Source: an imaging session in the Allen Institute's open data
# When the mouse settles, upper visual cortex answers the end of certain pictures

A mouse that has just stopped running and a mouse that has sat for a minute look the same on the wheel. Their visual cortex is not the same. In this animal, most neurons that answered the arrival of a picture were strongly amplified by running, and in primary visual cortex they lost most of that gain within two seconds of a stop. A second population, near the surface of that area, answered mainly when a picture disappeared. These cells reached full strength only after some 40 seconds of stillness. Most preferred one of just three pictures, and repetition did not weaken them.

The same eight familiar images were therefore carried by a changing mix of cells, depths and moments, depending on what the animal had been doing over the past minute. All measurements below come from one session in one mouse.

## The circuit and the experiment

Primary visual cortex (V1) receives its main input from the thalamus in layer 4. Signals pass from there to layers 2 and 3, whose excitatory neurons project to higher areas, including the neighbouring lateromedial area (LM). Local inhibitory cells and brain-wide modulators such as acetylcholine and noradrenaline regulate how strongly each stage responds.

The mouse, head-fixed on a wheel, was a 134-day-old male whose excitatory neurons made the calcium indicator GCaMP6f. A two-photon microscope followed 735 cells in V1 and 278 in LM, at four depths in each area, about 11 times a second. Here "upper V1" means the planes at 79 and 152 µm, probably layer 2/3. "Lower V1" means those at 227 and 302 µm. The deepest plane held distinctly larger cell bodies and may be layer 4 or the top of layer 5.

The mouse had been trained to lick when a picture changed and had seen these eight pictures in 25 earlier sessions. On this day the spout was withdrawn and nothing could be earned. For an hour, pictures flashed for 250 ms, separated by 500 ms of grey. The picture changed 356 times, and 196 flashes were left out. Five minutes of grey came before and after, and ten repeats of a 30-second film ended the session.

The animal ran for 37% of the hour, typically at about 44 cm/s, and the running was broken by brief pauses and by 11 long rests of roughly one to four minutes. The same pictures thus met the same cells in each state many times over.

## Many upper V1 cells wait for the picture to end

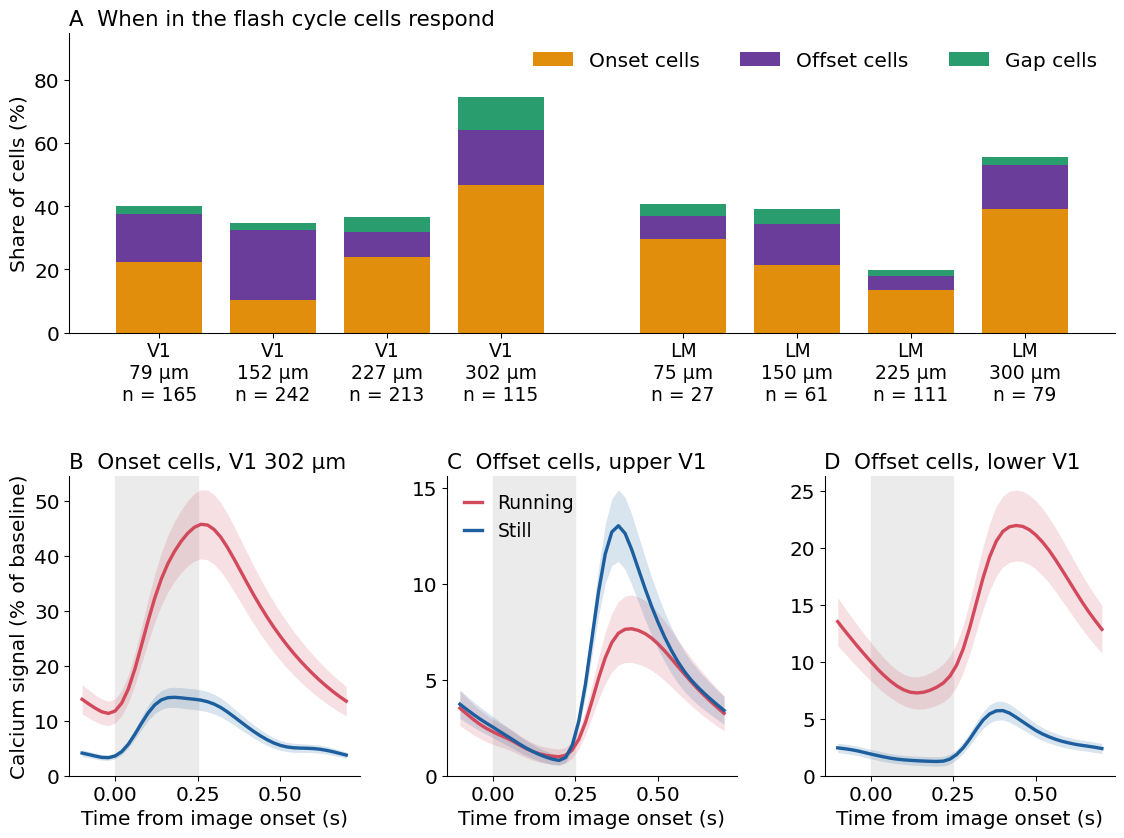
Of the 1,013 cells, 415 (41%) gave a reliable calcium rise at some point in the flash cycle, against at most two when flash times were scrambled. By the timing of their largest rise, 234 were onset cells, which responded while the picture was up. Another 142 were offset cells, which responded just after it vanished. The last 39 were gap cells, which climbed late in the grey interval. In the figure, grey bars mark the picture and bands show the standard error across cells.

The mix depended on depth (panel A). At 302 µm in V1, 75% of cells responded, compared with 35–40% in the three planes above. A similar increase with depth is known for gratings (O'Herron and colleagues, 2020). Less expected was the plane at 152 µm, where offset cells made up 54 of the 84 responders (64%). Their share was 38% at 79 µm and under a quarter in the two lower planes. Across upper V1, offset cells outnumbered onset cells by 79 to 62. That lead came from rest: during running alone, onset cells led by about two to one.

These 79 cells were particular about what had ended. Sixty-nine responded to only one or two of the eight pictures. Fourteen also had an onset response, but never to the picture whose ending they preferred. During long rests, their joint activity identified the picture just shown on 73% of held-out flashes, where chance is 12.5%.

Their signal was half risen about 55 ms after the picture ended, much like the 65–70 ms that neighbouring onset cells and those in LM took after it began. When a flash was omitted they stayed quiet, so they needed a real picture. Its duration never varied, however, so a long-delayed response to its arrival is not excluded.

The simplest explanation is a reversal of local contrast. When a dark patch returns to grey, that part of the screen brightens, and a cell tuned to the opposite of the picture's pattern receives its preferred input. Rebound from picture-specific inhibition would look similar, and calcium signals cannot separate the two.

## Running amplifies most responses but halves this one

Running made V1 onset responses 2.5 times larger (95% interval 2.4–2.7), and 143 of the 167 onset cells shared the increase. The factor was 2.1 in upper V1 and 2.8 at 302 µm, where the average rise for a preferred picture grew from about 10% to 28% of baseline fluorescence (panel B). LM onset cells gained less, about 1.5-fold.

In the deepest V1 plane this gain behaved like a switch. It was about as large below 25 cm/s as above 48 cm/s, and 87% of onset cells kept the same best picture in both states. The plane identified the picture on 83% of flashes in long rests and on about 99% during running.

Upper V1 offset cells went the other way (panel C). During running their summed response was 0.52 of its size in stillness (interval 0.44–0.63). Yet the 37 offset cells of lower V1 were amplified 3.5-fold (panel D).

The upper group was itself divided, largely by preferred picture, as described below. In 43 of the 79 cells the response fell to less than a third during running, while in 15 it more than tripled. The group as a whole still identified the picture during running (72%), so the information survived in a partly different set of cells. During the film, these cells were more active when the mouse ran.

Enhancement by locomotion is well established. One account has VIP interneurons silencing somatostatin interneurons and so releasing the excitatory cells. During visual stimulation, however, running can raise the activity of both inhibitory types, and its effects on interneurons vary with depth (Dipoppa and colleagues, 2018). That study found no depth trend in the visual gain of excitatory cells. Here the clearest depth difference came after the stimulus ended. One guess is that running adds excitation at all depths, together with inhibition near the surface that outlasts some pictures.

## Stopping starts a fast change and a slow one

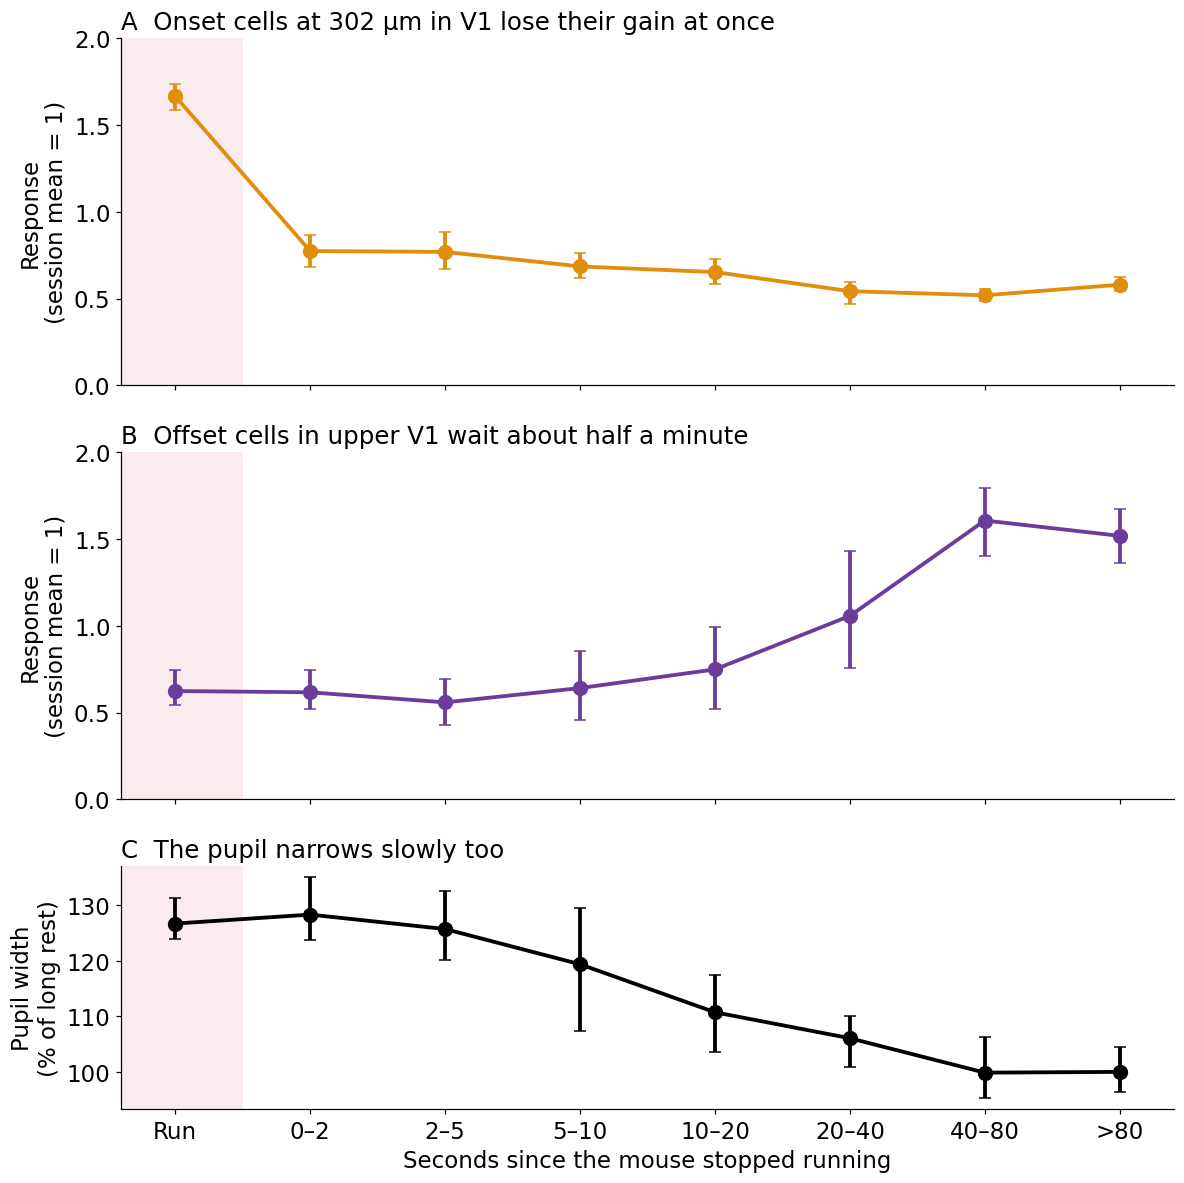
The figure follows responses after each stop, with 95% intervals for the cells and the middle half of measurements for the pupil. Onset cells at 302 µm fell from 1.67 times their session average to 0.77 within two seconds. That was about four-fifths of their whole decline, whereas onset cells in upper V1 and LM completed about half of theirs. The deep cells regained the high level within about a second of the next start.

The summed response of upper offset cells stayed near its running level, 0.6 of its average, for the first ten seconds of stillness. That flat stretch conceals an exchange, as the minority that preferred running weakened and the rest began to recover. The total then climbed, passing halfway at 20–40 seconds and levelling off at 1.5–1.6. After more than 40 seconds of rest, the response was 2.6 times that in the first ten seconds (interval 2.2–3.2), although the wheel was motionless in both cases. Sixty-seven of the 79 cells grew, and the increase appeared in all 11 long rests. The few offset cells at 227 µm also grew, about fourfold from a very low start. Those at 302 µm and in LM changed little (1.1-fold).

The growth was not a slow drift of the recording, because it appeared in both halves of the hour. It did not depend on choosing the cells: inferred firing just after the picture doubled across all 407 upper V1 cells. A recovery of focus after running should have helped all cells in a plane, but onset cells in the same planes weakened by about a quarter. With horizontal eye position matched, the growth was still 2.2-fold.

Falling arousal is the likeliest cause. The pupil was about 24% wider in the first ten seconds than in long rests, and it narrowed over a similar period, somewhat ahead of the cells. Within long rests, offset responses were 15–20% smaller when the pupil was in its widest third than in its narrowest, a marginal difference. The pupil was measurable only a fifth of the time during running and a third of the time just after, so this evidence is partial.

Reimer and colleagues (2016) found that when a mouse stops walking, noradrenergic axons in cortex quieten quickly, while cholinergic activity fades slowly along with the pupil. A reasonable guess is that a fast, movement-linked input sets the onset gain, and that lingering acetylcholine holds the upper offset cells down. Neither modulator was measured here. A narrowing pupil also changes the light reaching the retina, which could contribute.

## Three pictures dominate the resting offset response

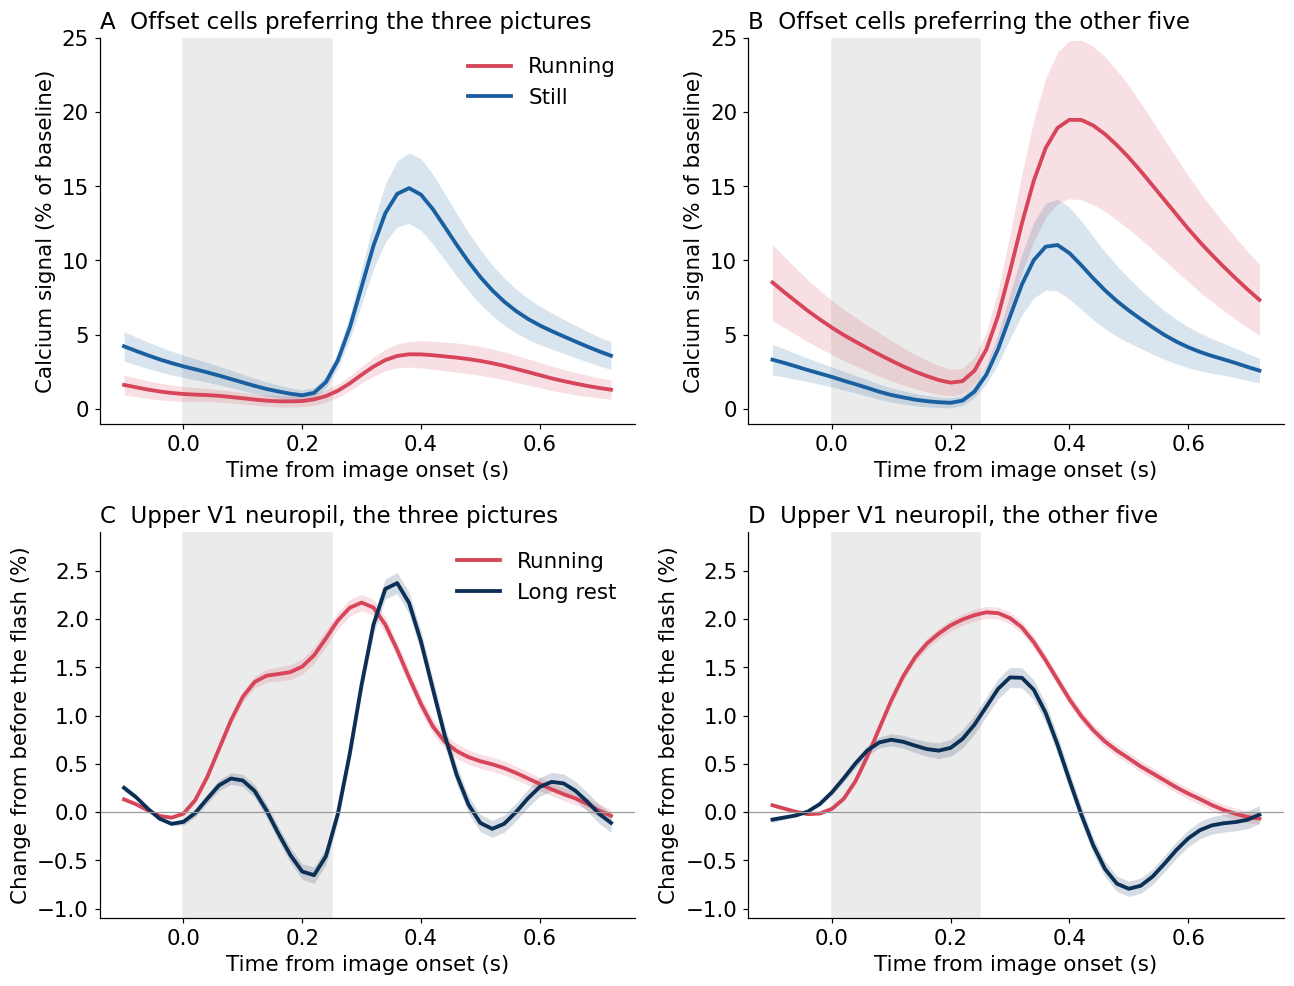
About three-quarters of upper offset cells preferred one of three pictures. Running cut their response to 0.24 of its size in stillness, about equally at both depths (panel A). Those preferring the other five pictures were instead amplified 1.8-fold (panel B). Across all upper V1 cells, inferred firing after the three pictures was four times higher in long rests than during running, and after the other five it was slightly lower. Depth still mattered, because running roughly tripled the lower V1 offset responses to the same three pictures.

The neuropil, the mesh of axons and dendrites between cell bodies, offers a clue. During running it gave one broad hump per flash. In long rests the three pictures briefly raised it and then pushed it below baseline, and it surged when they ended (panel C). The other five, on average, kept it above baseline while shown (panel D). Perhaps the three pictures suppress this patch of resting cortex and their ending releases it.

Averaged over all pictures, the resting neuropil peaked about 0.10, 0.33 and 0.64 seconds after picture onset, in LM as well as V1. The first two peaks follow the picture's arrival and departure. Only the small third one arose with no event on the screen, and it hints at ringing. Familiar stimuli are known to set off oscillations near 5 Hz in mouse V1, although also in moving and aroused mice (Gao, Lim and Chubykin, 2021). Possibly a 250 ms picture ends just as the network rebounds. This recording is too slow to establish a rhythm, and varying the picture's duration would test the guess.

Even in long rests, a preferred picture drew a clear response from an offset cell on only 28% of flashes. Pairs sharing a preferred picture tended to succeed or fail together, with a flash-to-flash correlation of 0.14, against 0.03 during running. Such shared fluctuation was not peculiar to them: resting onset cells had correlations of 0.09 in upper V1 and 0.21 at 302 µm.

## Repetition weakens onset responses and spares the upper offset response

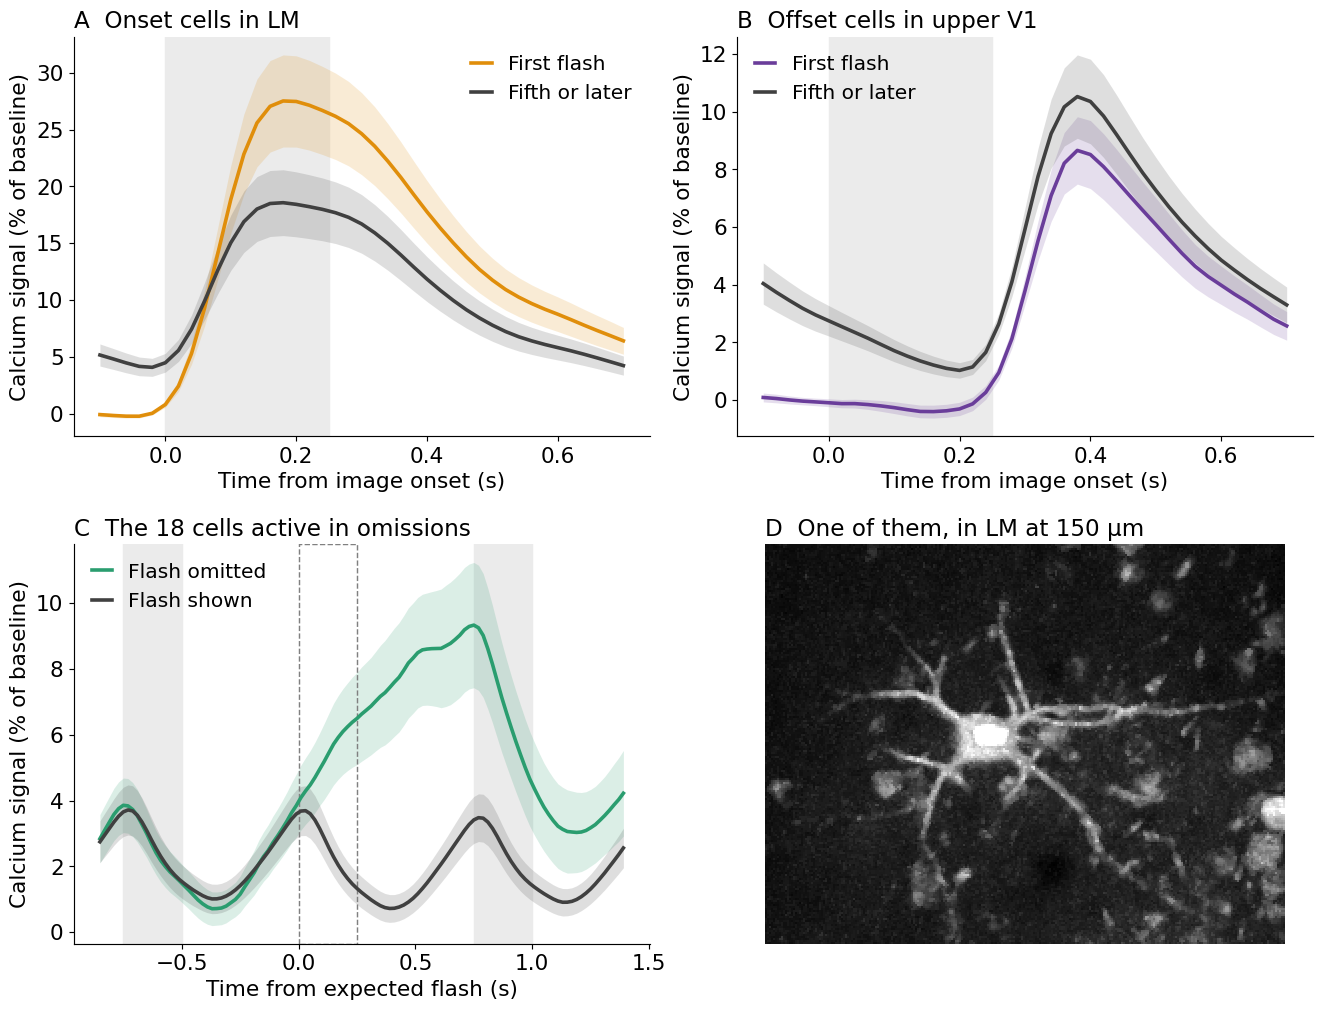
With no reward available, onset cells still favoured a changed picture. Allowing for calcium left from the previous flash, the first showing evoked 1.69 times the response to the fifth or later showing in LM (panel A). The factor was 1.55 in upper V1 and only 1.14 in lower V1. These factors were similar in running and stillness, and the mouse barely altered its speed at a change. In LM and upper V1, most of the advantage was gone by the second flash.

Lower V1 was thus the most sensitive to movement and the least to recent pictures. Upper V1 and LM could not be ranked: in inferred firing both factors were near 2.7, against 1.6 in lower V1. If lower V1 lies nearer the thalamic input, this fits adaptation being added within cortex, for instance through synapses that depress with use. An omission, which lengthens the recovery time, raised the next response to an unchanged picture 1.26-fold in V1 and 1.40-fold in LM. Recovery from adaptation could explain both effects, although an omission, like a change, is also a surprise.

Upper offset cells showed no overall advantage for the first flash (panel B). Their ratio was 0.88 (interval 0.75–1.01), with 0.82 in stillness and a modest 1.18 during running. LM offset cells did favour it, by about 1.2-fold. In the resting animal, the upper V1 cells reported the end of a much-repeated picture at least as strongly as the end of a new one. Whatever adapts their onset neighbours may be absent from their inputs or balanced, perhaps by inhibition that adapts as well.

## Cells active in omissions are continuing a climb

Eighteen cells, ten in V1 and eight in LM, became more active when a flash was left out (panel C). They might seem to signal a broken expectation. But 16 of them were already climbing during ordinary grey gaps. A picture cut the climb short, and an omission let it continue until the next picture came. In the still mouse, these cells were also active about twice as often during minutes of plain grey as during the flashes.

They are most simply understood as cells that pictures suppress and that recover when left alone. Electrical recordings in the same task likewise found that visual cortical firing ramps through an omission without interruption (Nitzan and Buzsáki, 2025). Eleven of the 18 belonged to the gap cells, a class that running amplified about fourfold.

One of the 18 was conspicuous (panel D): a large LM neuron whose radiating dendrites lit up with it. It gave a large rise more than three times as often on omissions as on shown flashes. Four apparent omission cells in the plane above were correlated with it and with each other, and are probably its branches, so they are not counted. Its very bright centre may indicate an overloaded cell, and its type is unknown.

## Most cells that ignore the pictures answer the film

Of the 598 cells without a reliable flash response, 332 (56%) responded repeatably to the film, or 207 if only large responses count. The film recruited them about as often as it recruited flash-responsive cells (also 56%). Their silence during the hour probably reflected narrow tuning, or a need for motion, that eight still pictures did not satisfy.

A quarter of all cells (257) responded to neither pictures, omissions nor film. The share was 10% at 302 µm in V1 and 25–29% in the V1 planes above. Accepting even the faintest reliable responses lowers the total to 158. These cells were alive and detectable, since 245 of the 257 produced at least three large calcium transients.

The flashes also seem to hold some cells down. In the still mouse, cells without a flash response were active 0.5% of the time on the opening grey screen, 0.3% during the flashes and 0.9% on the closing grey. Eighteen cells, mostly different from the omission group, were at least three times more active in both grey periods, where about four would be expected by chance. Broad inhibition recruited by the responding minority is a plausible cause. Cells are only found if they fire at some point, however, which exaggerates this contrast and hides neurons that never fired.

## What this session adds

The main contrasts are unlikely to be optical accidents. The opposite effects of running were present before any correction for neuropil, survived removal of 19 likely duplicate pairs and held in both halves of the hour. They varied little with sideways brain motion. Still, each depth is a single field of view, and V1 and LM may have been looking at different parts of the pictures. Another patch of V1 might favour other pictures. With no task session or unfamiliar pictures for comparison, the session cannot say whether the offset response depends on learning or on having nothing to do.

Within those limits, stillness in this cortex comprised at least two states. Deep V1 onset cells left the running state almost as soon as the legs stopped. Upper V1 took most of a minute to settle, and once it had, its strongest responses came after certain pictures were gone.

